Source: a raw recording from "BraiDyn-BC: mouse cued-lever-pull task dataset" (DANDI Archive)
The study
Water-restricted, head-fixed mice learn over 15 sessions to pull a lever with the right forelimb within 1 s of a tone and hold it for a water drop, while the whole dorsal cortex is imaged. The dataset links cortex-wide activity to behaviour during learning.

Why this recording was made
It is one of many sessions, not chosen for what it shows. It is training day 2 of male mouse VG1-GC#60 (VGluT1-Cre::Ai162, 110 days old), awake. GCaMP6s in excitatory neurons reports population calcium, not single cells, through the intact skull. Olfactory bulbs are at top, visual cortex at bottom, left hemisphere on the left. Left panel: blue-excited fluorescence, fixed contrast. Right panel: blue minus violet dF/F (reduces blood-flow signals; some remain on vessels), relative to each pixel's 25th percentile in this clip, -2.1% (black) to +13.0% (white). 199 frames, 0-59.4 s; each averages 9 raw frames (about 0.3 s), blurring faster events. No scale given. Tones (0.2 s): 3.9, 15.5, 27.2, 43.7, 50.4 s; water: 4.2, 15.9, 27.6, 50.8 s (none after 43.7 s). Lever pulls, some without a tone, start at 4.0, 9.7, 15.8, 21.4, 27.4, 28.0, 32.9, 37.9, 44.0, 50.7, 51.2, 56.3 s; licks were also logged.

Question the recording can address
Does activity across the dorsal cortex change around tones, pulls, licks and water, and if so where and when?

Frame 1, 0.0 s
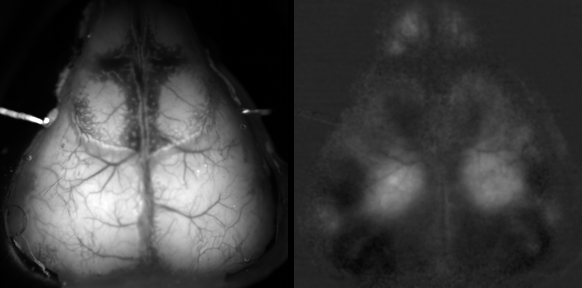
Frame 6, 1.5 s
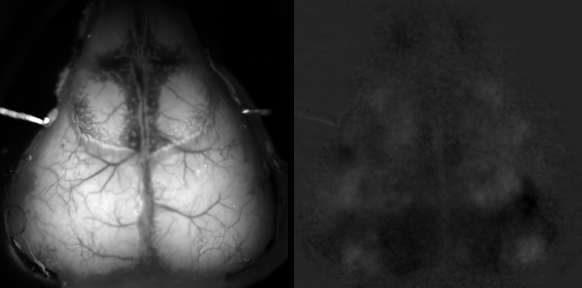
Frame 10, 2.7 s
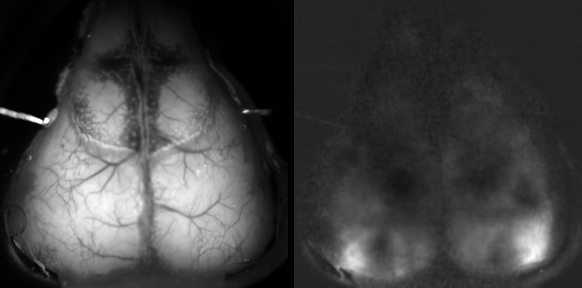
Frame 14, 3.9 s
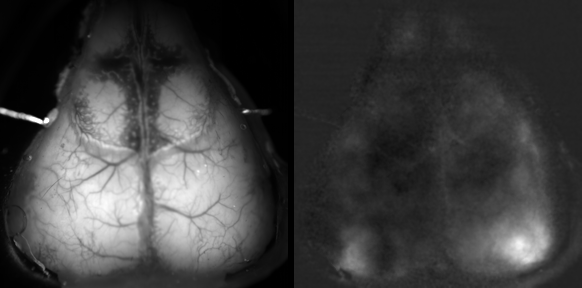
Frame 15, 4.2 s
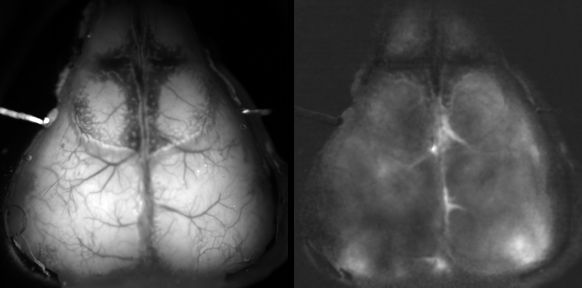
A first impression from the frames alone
Tone and no-tone pulls separate by waiting time, as if pulling early resets the tone clock. Measured from the onset of the previous bout, all five later no-tone bouts start after 5.0-5.7 s (9.7, 21.4, 32.9, 37.9, 56.3 s). The four later tones come after 5.8, 5.8, 5.8 and 6.4 s, and each pull follows 0.2-0.3 s later. A mouse timing its own pulls, with a tone played only if it waits long enough, would produce this split. Tones would then select the longer waits rather than start a separate behaviour, which could explain why cortex looks alike with and without them. The times come from the log. The reset rule and interval timing are inference from nine intervals.

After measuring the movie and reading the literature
Task rule delays tones after early lever pulls
In this one-minute clip the mouse's five uncued lever pulls come after slightly shorter waits than the four tones that can be timed, as expected because the task computer postpones the next tone whenever the mouse pulls early, a rule the source paper states.

Two tests that the claim needs could not be run: waiting times over the whole 30 min session, and reading the task code. What follows rests on one minute, with four timed tones and five untoned pulls.

A thirsty mouse that has just pulled the lever must wait before the next tone. Here it pulls in ten bouts, five after a tone and five without. The first reader saw that the tones come at the longer waits and guessed that an early pull postpones the tone. That is right, and it is the printed design: a 3-4 s interval, extended by another 3-4 s if the mouse pulls during it, repeated in the Fig. 3 caption. Any animal with variable waits will tend to show this.

The logged numbers reproduce from bout onset: 5 of 5 untoned bouts by 5.7 s, 4 of 4 tones from 5.8 s. The margin is one rounding unit and vanishes when waits are measured from lever release (3.5-4.4 versus 4.3-4.9 s). Another mouse on day 2 shows overlap; the same mouse on day 8 shows separation. The cortex independently marks the bouts: each rises around a pull, 5.1-6.6 s apart.

The further idea, that tones only pick out longer waits, is not established either way on day 2. Pulls crowd after the tone (p=0.018), but the result weakens to p=0.087 when only late waits are compared, and a Gaussian self-timer produces such short latencies one time in ten. On day 8 the same mouse is clearly tone-driven (p at most 0.0015 in every window), while the other mouse shows no effect. The likeliest account, by inference, is a race between impatience and tone, as in established models (reviewed in PMC12005370). Mice imaged by wide-field are already known to learn a lever lockout (PMC9671502).

Nor is the cortex shown to be identical with and without tones. Sensorimotor and frontal peaks do not differ detectably in five bouts each, but frontal signal is slightly higher just before and just after toned pulls (uncorrected p=0.016-0.056). With 24 tests and 0.3 s frames this may be chance, sub-frame timing or a real cue effect.

The near-periodic cortical signal is best read as repeated pulling paced by the rule and the mouse's waiting. No such rhythm appears in one rest clip of the same mouse, but cause was not tested.

Display processing cannot create the wait split, since it comes from the log; rounding, the choice of onset, and the short excerpt can sharpen it. The practical lesson, by inference from the rule, is that toned and untoned pulls in this task should be matched for waiting time before they are compared.

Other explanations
1. Pure self-timing on day 2, tone irrelevant (about 25%). For: late-wait comparison p=0.087; Gaussian self-timer p=0.10; one latency of only 0.1 s; tight untoned waits of 3.5-4.4 s. Against: 4 of 4 latencies of 0.2-0.3 s on timed tones, lower AIC for triggering, hazard tests from 2.5-3.5 s (p=0.001-0.018), day 8 of the same mouse.
2. Pure reaction to the tone plus random pulls (about 5%). Against: 5 of 10 bouts untoned, regularly spaced.
3. Tones scheduled independently of pulls: excluded by the printed Methods.
4. Intrinsic cortical or arousal rhythm driving pulls: not needed; not seen at rest in the same mouse (1 clip). Not excluded.
5. Processing artefact: the wait split comes from the event log, so dF/F scaling, baseline choice or 9-frame averaging cannot create it. Log rounding (0.1 s), choosing onset over release, and a one-minute excerpt of a 30 min session can. Averaging to 0.3 s could hide or create small early frontal differences.

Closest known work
PMC12307678 (opened): the nearest; states the rule itself. Left over: wait distributions by cue, which I did not find there.
PMC9671502 (opened, passages): head-fixed mice, wide-field imaging, uncued lever pull with a 3 s lockout; inter-pull intervals peak at 3 s in mice M3-M6, and oscillations in the neural data are called likely enforced by repetitive pulls. Same: learned pull spacing and periodic cortical signal. Differs: no tone.
PMC12005370 (opened, passages): rats, reaction-time and self-timed lever release; reviews deadline and clock-versus-signal race models. Same idea of early responses competing with cued ones. Differs: rats, 0.5-1.5 s foreperiods, lesions.
PMC10120783 (not opened, abstract): wide-field imaging of internally versus externally driven locomotion, with a larger M2 role in internal.

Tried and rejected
Waits from release instead of onset: overlap. Tone-irrelevant simulations: release separation 5-17% for plausible ITIs, at or below 0.1% for a literal 3-4 s from release. Hazard test over 16 window choices per clip: main clip p=0.001-0.087, 983 p at most 0.0015, 837 p=0.22-0.93. Missed tones in clip 916 (10 of 11 usable): mean change -0.36%, p=0.67; the same test finds +2.78%, p=0.0024 in the main clip, where pulls follow; 916 is another, noisier mouse, so a small tone response is not excluded. Restart versus additive extension: not decided. Visual-region activity before pulls as a sign of waiting: variable in both groups.

